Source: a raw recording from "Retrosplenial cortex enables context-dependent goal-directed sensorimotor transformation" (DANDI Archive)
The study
Thirsty head-fixed mice can earn water by licking within 1 s of a 3 ms whisker deflection, but only during one of two background noises; licking after a tone is always rewarded. The authors image left dorsal cortex and, in some sessions, aim a blue laser at one site per trial, to excite inhibitory neurons in VGAT-ChR2 mice or as a light-only control in others.

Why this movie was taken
One of many task recordings, collected to study how context changes cortical activity flow from sensation to movement. Awake mouse PB189 (VGAT-ChR2 inferred); widefield jRGECO1a through cleared skull, brighter meaning more population calcium. One dF/F panel, -3.1% (black) to +9.3% (white); anterior right, lateral up, midline at bottom. Four 5 s trials are joined (jumps at 5, 10, 15 s); 0.1 s per frame, five raw frames averaged. Pink noise, whisker rewarded. Whisker deflection at 1, 11 and 16 s (first licks ~1.5, 11.4, 16.3 s; water); no stimulus or lick response at 6 s. Laser lasts 1 s from each trial time: at x 61%, y 60% at 11 s, otherwise at a control site off the left edge. A bright spot under the laser is artefact. Blood volume also alters brightness; no haemodynamic, motion or bleaching correction; no single cells.

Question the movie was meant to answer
Where and when does cortical fluorescence change around stimulus, licking and laser, and does it differ between trials?

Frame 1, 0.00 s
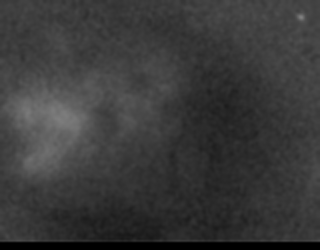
The dorsal cortex of this awake mouse is active before any stimulus arrives, one second before the first whisker deflection. Its posterior part, probably visual and neighbouring association cortex, carries a patch of raised jRGECO1a signal a few percent above baseline. The frontal and motor territory and a posterior strip beside the midline, probably retrosplenial cortex, sit at or slightly below baseline. This is most likely spontaneous or arousal-related activity, although uncorrected blood volume could contribute to a pattern this broad.

jRGECO1a brightens when calcium enters firing neurons, so each point pools many cell bodies, dendrites and axons. In other work, a brief whisker deflection reaches barrel cortex through brainstem and thalamus within tens of milliseconds, then engages secondary somatosensory and whisker motor cortex. Licking recruits frontal and tongue-jaw motor areas, followed by broad movement- and reward-related activity.

Here pink noise marks the whisker as rewarded, so a deflection should be turned into a lick. The laser, by exciting VGAT-expressing inhibitory neurons, can silence nearby excitatory cells and test whether a site is needed for that conversion. It sits at an off-cortex control site in three trials and over cortex, in the frontal half of the view, in the third. No evoked response is present yet.

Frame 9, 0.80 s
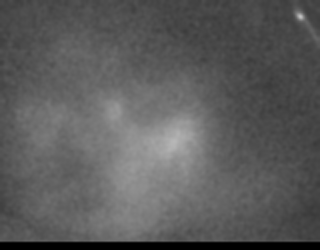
The cortex passes activity between regions before any whisker input, so this is ongoing, self-generated activity rather than a sensory response. The posterior, probably visual and association, population stays active to about 0.3 s and then fades. A compact population further forward, between the expected whisker and tongue-jaw parts of somatosensory cortex, peaks near 0.5 s and has largely subsided by 0.7 s. Then, within about 0.1 s, a much broader area becomes active, strongest (about 4%) in a more anterior and medial zone, probably limb somatosensory or adjoining motor cortex, and extending back toward the midline. A separate small focus lights up where whisker somatosensory cortex should lie, perhaps because the mouse whisks. Far frontal and anterolateral cortex joins only weakly.

Such a fast, regional rise fits synchronous firing better than blood volume, which usually changes over a second or so; this weakens the earlier haemodynamic alternative. Spontaneous movement is a likely driver, because a bright streak appears at the frontal edge of the view at the same moment, though an arousal shift remains possible. The whisker volley will therefore arrive in a cortex already above its earlier level, so later brightness cannot all be credited to the stimulus.

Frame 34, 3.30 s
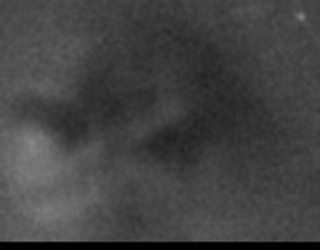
The cortex has gone through a large task-period activation and then fallen quiet. After the deflection jRGECO1a signal rises widely, reaching about 4% in frontal cortex by 1.3 s. It is strongest, near 8%, in the probable limb sensorimotor zone already active beforehand, so whisker input and ongoing movement cannot be separated. By 1.4 s, just before the first lick near 1.5 s, a compact lateral focus brightens at the expected tongue-jaw somatosensory area, probably with mouth movement leading into the lick. Frontal signal then weakens by 1.6 s. The sensorimotor zone eases at 1.8 s, bursts again at 2.0 s and stays high to 2.4 s, together with visual cortex, probably carrying licking and body-movement feedback.

Activity collapses by 2.5 s, and much sensorimotor cortex is below baseline by 3.3 s while posteromedial cortex stays raised. Reduced firing could explain this dip, but so could delayed blood inflow absorbing light.

Posterolateral cortex, the part nearest the off-cortex laser, dims from the first frame of light and recovers within 0.2 s of its end. Stray light exciting inhibitory neurons would do this. The same edge dims with this light in most other jRGECO1a recordings from this study, but not in a calcium-insensitive control, although task-related suppression is not excluded here.

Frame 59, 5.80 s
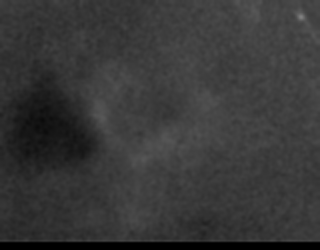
Posterior, probably visual, cortex now swings through its own cycle of activity with no scheduled stimulus and the laser off. From 3.6 to 4.0 s its jRGECO1a signal is 3-4% up while sensorimotor cortex sinks, to nearly 3% below baseline at 3.9 s. By 4.1 s the surge is gone and the posterior midline, probably retrosplenial cortex, is most active. Somatosensory cortex bottoms out at 4.3-4.5 s as frontal cortex recovers. Visual and posteromedial cortex then flicker together from frame to frame, below -3% at 4.4 and 4.9 s but above baseline at 4.5 and 4.7 s. Such swings are too fast for blood volume and suggest a synchronous rhythm of a few hertz, near the limit of this sampling. In other awake mice, voltage imaging found 5-Hz bouts shared by visual and retrosplenial cortex (PMC12894671).

At 5 s a new trial begins, so the change across the join is not a response. Somatosensory cortex is modestly active at 5.0 s, breaks into several weak patches by 5.4 s and fades, while visual cortex sinks repeatedly and is low at 5.8 s.

A visual dip alone is therefore no sign of stray-light inhibition. These dips, however, affect the posterolateral edge much less than visual cortex, unlike the dimming at 1.2 s.

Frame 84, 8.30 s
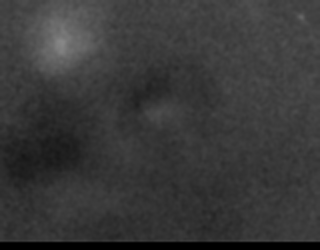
With no whisker deflection and no lick response, the cortex never mounts the broad activation that reached frontal areas at 1.2 s; frontal jRGECO1a stays near baseline through the first second, which supports a task origin for that earlier event. Probable limb sensorimotor cortex brightens briefly to about 2% at 6.0 s, somatosensory cortex stays only modestly active, and a compact sensorimotor population is active again by 7.0 s.

Posterior, probably visual, cortex was already low. As the off-cortex light starts, the posterolateral edge drops about 2% within 0.2 s and stays down, while visual cortex flickers between just below baseline and the display floor. Both recover within 0.2 s of light-off, and visual cortex surges to about 4% by 7.3 s. This timing fits stray light driving inhibitory neurons, followed by release, and shows that the posterolateral dimming needs no whisker stimulus or lick. The flicker resembles that before 5 s, so a spontaneous rhythm probably rides on it.

By 7.9 s activity has split into posterior patches and a broad sensorimotor zone, perhaps reflecting movement or arousal. Most of it is gone by 8.3 s, leaving one posterolateral focus, perhaps in auditory or neighbouring cortex. Such quick turnover suggests synchronous firing more than blood flow.

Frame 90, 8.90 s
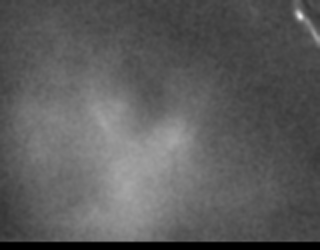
The cortex generates another broad activation with no stimulus and the laser long off, so this is internally or movement-driven activity. The posterolateral focus fades as the posteromedial, probably visual, dip recovers by about 8.6 s. Weak posterior and somatosensory patches then build through 8.7 s, the posterior midline, probably retrosplenial, joins at 8.8 s, and by 8.9 s jRGECO1a signal is high through posterior and medial sensorimotor cortex. One compact somatosensory population, perhaps near barrel cortex, dips deepest at 8.4 s and still lags its neighbours, which suggests locally reduced firing or a local blood-volume effect.

The final jump within 0.1 s favours synchronous firing, probably tied to movement or arousal. A sharp streak at the frontal edge appears just beforehand and may mark movement, so motion could add to the brightness.

Frontal cortex rises only modestly, resembling the event near 0.8 s. The visual dip here comes without laser light, yet posterolateral cortex stays active through it. That differs from 6.0-7.0 s, when the posterolateral edge was low throughout the light.

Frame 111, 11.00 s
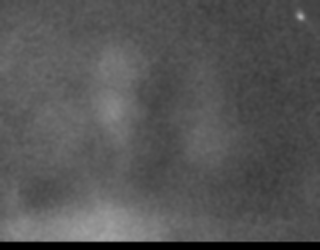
The cortex finishes its spontaneous episode and, in the next trial, runs through another before the whisker moves. Posterior and sensorimotor activity peaks at 9.0 s and drains away by 9.6 s, leaving frontolateral sensorimotor cortex below baseline and a posterior, probably visual, focus still active.

The trial join at 10 s makes that brightening uninterpretable as a response. Within the new trial, the visual territory starts strongly active and shrinks to a crescent nearer the midline by 10.6 s. From 10.7 s visual and posterior-midline, probably retrosplenial, cortex dip and recover together from frame to frame, which suggests a shared fast rhythm more than a visual-to-retrosplenial sequence like that near 4 s. A more lateral patch, near tongue-jaw somatosensory cortex, persists to 10.8 s, then weakens.

At 11.0 s, the frame of whisker and laser onset, a compact focus stands out at the expected whisker somatosensory site, with a fainter extension toward secondary whisker cortex. It was absent 0.1 s before, so it is probably the first cortical whisker response, although posterior cortex brightens with it; a focus at this site also appears in the stimulus frame of some other whisker trials in this study. The faint patch at the laser target is probably the first trace of the light artefact. Unlike the first trial, input arrives as sensorimotor activity is falling.

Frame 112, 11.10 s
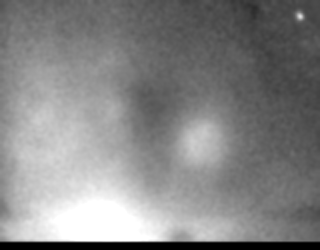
Posterior and medial cortex surges within 0.1 s of the whisker deflection and laser onset, before the first lick near 11.4 s. Probable retrosplenial cortex climbs from about 3% to the top of the display range, so the true jRGECO1a peak is hidden, and neighbouring visual and posteromedial cortex gains a similar 5-6%. The activation reaches forward too: medial frontal, probably whisker motor, cortex rises about 3% and frontolateral cortex about 2%. Blood inflow is too slow for this, so synchronous firing probably contributes. Movement could inflate the midline, however, because in a calcium-insensitive control from this study the midline brightened 5-6% within half a second of a deflection while central cortex stayed below 2%. The surge may combine stimulus, arousal and a spontaneous wave, since retrosplenial cortex was already raised.

The compact whisker-cortex focus brightens further but is now swamped by its surroundings. The round frontal-half spot matches the laser target and is artefact, masking any silencing of excitatory cells there; the faint patch at 11.00 s was probably its beginning. The dim band behind the target first showed in that same frame, which already held some laser light, so it can be neither credited to inhibition nor dismissed.

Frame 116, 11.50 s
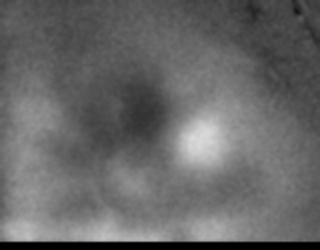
The visual part of the posterior surge collapses as the mouse begins to lick, while the midline holds part of its signal. Probable retrosplenial cortex peaks first. Neighbouring visual and association cortex peaks about 0.1 s later, at 11.2 s, and by 11.5 s has lost about two thirds of its jRGECO1a signal; the posterior midline is still some 4% up. A visual rise and fall this brief fits a synchronous volley, though the indicator's decay probably stretches the tail.

Frontolateral cortex gains further, to about 3-4% at 11.3-11.4 s, and holds most of it through the first lick near 11.4 s, perhaps carrying lick preparation and execution. Dark streaks at the frontal edge also appear from 11.2 s, so movement may contribute, including to the midline.

About 2 mm behind the laser target, probable whisker somatosensory cortex falls from 2% at 11.2 s to just below baseline by 11.5 s, and the dip spreads backward. Inhibition or lost excitatory input could cause this; in other VGAT-ChR2 mice suppression extends more than 1 mm from the light (PMC6892606). But the same spot also lagged its neighbours around licking in the first trial, so a task-related pause, spontaneous decline or blood inflow could contribute. The lick shows that any silencing here did not block the response.

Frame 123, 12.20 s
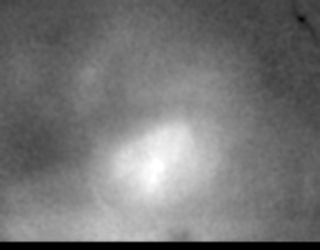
Sensorimotor cortex fires strongly as the laser ends, probably a release from inhibition. While light was on, the somatosensory dip behind the target deepened to 11.9 s, when it lay 2% below baseline and briefly merged with a low zone over much of visual and posteromedial cortex. The limb sensorimotor zone averaged only 3% between 11.3 and 11.9 s despite licking, against 6% at the same delay in the first trial. The laser spot is gone at 12.1 s, yet jRGECO1a signal there jumps from 3% to 7%, peaks above 8% at 12.2 s just behind and medial to the target, and the dip refills.

Once VGAT neurons stop firing, excitatory cells can rebound or respond to withheld licking and reward input. Spike recordings elsewhere show rebound after photoinhibition decaying over hundreds of milliseconds (PMC6892606). This strengthens the inhibition reading of the dip.

A spontaneous or movement-linked burst remains possible: similar events came near 0.8 and 8.9 s, and in the first trial this zone also surged, from 5% to 7.5%, at 2.0 s as the off-cortex light ended. Frontal-edge streaks weaken simultaneously, suggesting some movement change.

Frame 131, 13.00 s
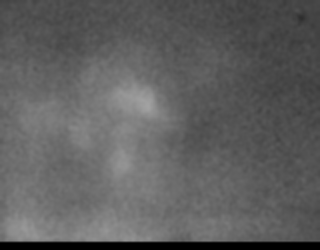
The sensorimotor burst winds down over about 0.6 s while activity reappears further back and more laterally. Its jRGECO1a signal is still strong at 12.3 s, recedes through 12.7 s, and by 12.9 s has broken into small foci along its rear side. Visual cortex earlier lost about two thirds of its signal in 0.3 s, so indicator decay alone probably does not explain this slower fall; firing likely continued, perhaps with licking and reward feedback. In the first trial this zone had collapsed by 1.5 s after the deflection; here it is still active at 1.7 s, which fits activity delayed by the laser, though one trial cannot exclude a movement-linked event.

From 12.8 s a compact lateral population, probably in somatosensory cortex, becomes active and holds to 13.0 s. Cortex at the former target falls to about 1%, below most of its neighbours, well after light-off, so lower firing or delayed blood inflow is likelier than direct inhibition. The posteromedial low zone has refilled, the posterior midline is still about 3% up, and frontal cortex fades.

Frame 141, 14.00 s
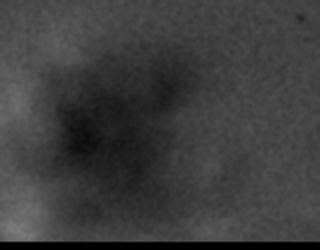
After the licking-related activation, cortical activity shifts backward and then much of sensorimotor and posterior cortex falls quiet together. The compact lateral somatosensory population fades by 13.5 s while posterior, probably visual, cortex builds from 13.2 s and fires most strongly at 13.7 s. Most of that jRGECO1a signal is lost between 13.8 and 14.0 s. Meanwhile a broad area from somatosensory to posteromedial cortex drops well below baseline, deepest just anterior to the former visual focus. The abrupt fall suggests a synchronous pause in firing, perhaps a network down-state; delayed blood inflow may deepen it but is too slow to explain it alone. A posteromedial dip at 13.2 s that mostly refills by 13.3 s also suggests rapid neural fluctuation.

Visual cortex surged and emptied at about the same delay, 2.7 s after deflection, in the first trial, so this may be a post-reward sequence rather than a laser effect, though similar spontaneous surges weaken that link. Retrosplenial cortex does not clearly follow this time. Frontal cortex stays near baseline.

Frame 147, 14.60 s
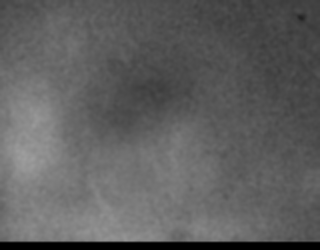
The quiet zone breaks up and then largely recovers, 3 to 3.6 s after the deflection and with the laser off. By 14.1 s its posterior part has refilled while medial sensorimotor cortex is still deeply low. At 14.2–14.4 s separate posterior, medial and lateral populations hold the jRGECO1a signal down to differing degrees. By 14.5 s the medial population has recovered and the low activity is concentrated in probable somatosensory cortex, which mostly refills within the next 0.1 s. This refines my earlier down-state idea: neighbouring populations pause and resume on their own schedules, rather than as one uniform network state. Blood volume is too slow to reshape the dip this way, though a thin vessel-like line in posteromedial cortex suggests some contribution from blood or motion.

Posterior, probably visual, cortex instead builds steadily from 14.2 to 14.5 s, to about 4%. At 14.6 s signal steps up by 1–2% across most of the cortex in front of it, along the midline, in medial sensorimotor cortex and in frontolateral cortex, which moves from baseline to about 1.4%. A step this widespread fits arousal or movement better than a local event.

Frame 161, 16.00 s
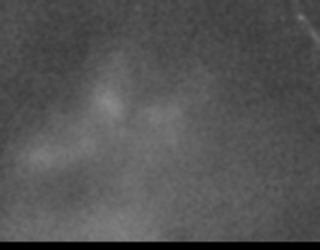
Posterior, probably visual, cortex runs through another rapid off-on cycle before the whisker input, with the laser off. Its activity and that of the midline wane by 14.8 s, leaving a small medial sensorimotor patch; the trial join at 15 s prevents linking this to what follows. At 15.1 s an oblique band of somatosensory to sensorimotor cortex is active while visual cortex is low. The band has largely faded by 15.3 s as the visual dip deepens, bordered by a small active focus. The dip mostly refills by 15.5 s, too fast for blood volume alone, so a brief synchronous pause in firing is likely.

At 15.6 s a compact focus appears at the expected whisker somatosensory site, before any deflection, and by 15.8 s visual cortex and a band reaching somatosensory cortex are active. At 16.0 s, the frame of the deflection and off-cortex laser, that whisker-cortex focus stands out again, perhaps an early whisker response; its earlier spontaneous appearance makes this less certain than at 11.0 s. Posterolateral cortex, nearest the light, drops within the same frame, as it did at 1.0 and 6.0 s, which supports stray-light inhibition there. Frontal cortex remains near baseline. A bright frontal-edge streak probably reflects movement, since similar streaks came at 8.9 s without light.

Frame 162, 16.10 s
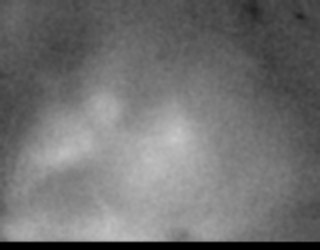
Cortex moves into a broad, synchronous activation within 0.1 s of the whisker deflection, before the first lick near 16.3 s. Visual, retrosplenial and medial sensorimotor populations rise together, and jRGECO1a signal also climbs by about 2% or more through medial and frontolateral frontal cortex, to 3-4%. Only the posterolateral edge, nearest the off-cortex light, barely rises. This is too fast for blood inflow. It probably combines whisker input with arousal or early movement, and dark spots replacing the frontal-edge streak leave room for a motion contribution.

The compact whisker-cortex focus brightens roughly in step with its surroundings and is now outshone, so it remains only a probable whisker response. A posteromedial pocket rises less than its neighbours.

At the same delay in the third trial, retrosplenial cortex dominated and frontal cortex rose by a comparable amount. Here the strongest sensorimotor focus, over 5%, lies just behind the former laser target, where the third trial reached under 4%. That fits local inhibition having withheld some of this activity, but the starting states differed and the contrast is modest at this moment.

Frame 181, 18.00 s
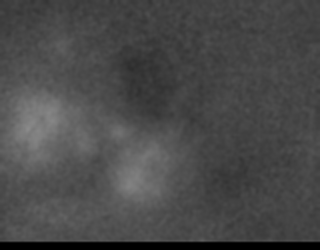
The cortex turns the broad early activation into a sustained sensorimotor burst as licking begins. By 16.4 s, just after the first lick, visual activity is falling while jRGECO1a signal climbs behind the former laser target and reaches about 4-5% in frontal cortex. A separate lateral focus appears at the expected tongue-jaw somatosensory area, as it did around the first lick at 1.4 s, probably with tongue and jaw movement. The strongest activity then concentrates in the sensorimotor zone, which saturates the display from 16.8 to 17.0 s as the frontal and midline signals ease. Licking, reward and limb movement could all drive this.

The burst builds while the off-cortex laser is still on, averaging 8% from 16.3 to 16.9 s, whereas in the third trial it waited until light-off. This supports on-target inhibition delaying it, and shows that a similar burst needs no rebound from local inhibition.

Posterolateral cortex stays low during the light and recovers within 0.1 s of its end. The same happened without stimulus or lick at 6 s, so stray-light inhibition is likelier than task-related suppression.

By 18.0 s only weak sensorimotor activity remains, visual cortex keeps a focus of about 2%, and lateral somatosensory cortex dips, through reduced firing or delayed blood inflow.

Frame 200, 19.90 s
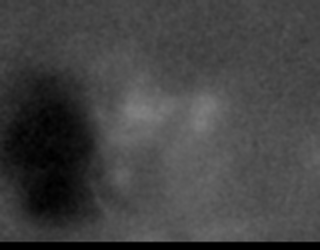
Visual and somatosensory cortex trade places with the laser off. Early on, visual cortex is still active while probable somatosensory cortex dips more deeply, near 18.3 s. Visual activity is lost by 18.5 s, and posteromedial cortex pauses deeply at 18.5 and again at 18.9 s, refilling within 0.1 s of the second pause. Posterior cortex is low again at 19.3-19.4 s and back near baseline at 19.6-19.7 s as a broad somatosensory-sensorimotor population fires, peaking above 5% at 19.7 s. It then plunges to the display floor by 19.8-19.9 s, hiding its true depth, while two somatosensory foci outlast the broader activation.

Losing this much jRGECO1a signal within 0.1-0.2 s is too fast for blood volume alone, so posterior neurons probably paused together, in a flicker like those near 4.5 and 6.5 s. Movement or arousal could drive the opposing changes, but behaviour is not visible. These pauses need no light, yet they largely spare the posterolateral edge that dimmed in every off-cortex-laser trial, so they do not argue against stray-light inhibition there.

Visual cortex was already waning by 18.5 s, so the surge I placed about 2.7 s after deflection does not reliably follow reward. Frontal cortex joins the somatosensory activation modestly, at about 1.5-2% from 19.4 to 19.8 s.

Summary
Neurons across mouse dorsal cortex fire in large, shifting regional groups, and task events act on that ongoing activity. In this awake mouse, jRGECO1a signal rose broadly before any stimulus (0.8 s), again without one (8.9 s), and moved between visual, retrosplenial and somatosensory territories within tenths of a second.

In all three whisker trials, broad activation reached frontal cortex within 0.1-0.2 s, before licking. In the two with off-cortex light, a strong sensorimotor burst accompanied licking, lasting to 2.4 s and peaking at 16.8-17.0 s, and a tongue-jaw somatosensory focus appeared around the first lick (1.4, 16.4 s). Whisker input, licking, reward and movement probably all contribute. Without stimulus or lick response, frontal cortex stayed near baseline from 6 to 7 s.

With light on cortex, retrosplenial and visual cortex surged at 11.1–11.2 s. Whisker somatosensory cortex about 2 mm behind the target dimmed until 11.9 s, the limb sensorimotor zone stayed near 3%, and it burst at 12.1–12.2 s as light ended, a pattern consistent with local inhibition and release.

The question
Partly. Whisker trials differ from the no-stimulus trial in their frontal activation. A compact focus at the whisker somatosensory site stands out in the stimulus frame at 11.0 s and, less clearly, at 1.0 and 16.0 s, but not at 6.0 s; it is a probable whisker response, though similar foci arise spontaneously (0.8, 15.6 s). Sensorimotor signal averaged 6% and 8% during licking in the first and last trials (0.3-0.9 s after deflection), but 3% with on-target light; the mouse still licked.

The off-cortex light is not neutral: the posterolateral edge dimmed at 1.0, 6.0 and 16.0 s and recovered at light-off each time, probably stray-light inhibition. The laser artefact hides the target itself. One trial per condition, differing starting states, unseen movement and uncorrected blood volume prevent firm causal claims. The midline surge is the least secure, since movement brightened the midline by a similar amount in a calcium-insensitive control.

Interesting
1. Visual cortex flickers from frame to frame, often with posteromedial and retrosplenial cortex (4.4–4.9, 6.0–7.0, 10.7–11.0 s), and pauses deeply at 19.8 s. This could be a rhythm of a few hertz; 5-Hz bouts shared by visual and retrosplenial cortex are known from voltage imaging (PMC12894671). I am fairly confident that it is largely neural, given its speed, but not of its frequency or cause. Faster imaging with electrodes, pupil and body video would test it.

2. Sensorimotor cortex bursts when on-target light ends (12.1–12.2 s). Rebound, known after photoinhibition (PMC6892606), or delayed lick and reward feedback could explain this; confidence is low to moderate, because similar bursts occur without on-target light, including one at 2.0 s as off-cortex light ended. Varying light duration, ramping its offset, and comparing opsin-negative mice and no-lick trials would separate them.

3. Stray light from the off-cortex control site probably inhibits posterolateral cortex. Confidence is moderate to high: most control-light trials in other jRGECO1a recordings from this study show it, and a tdTomato control does not. Moving the control spot further away, or shielding the edge, would test it.

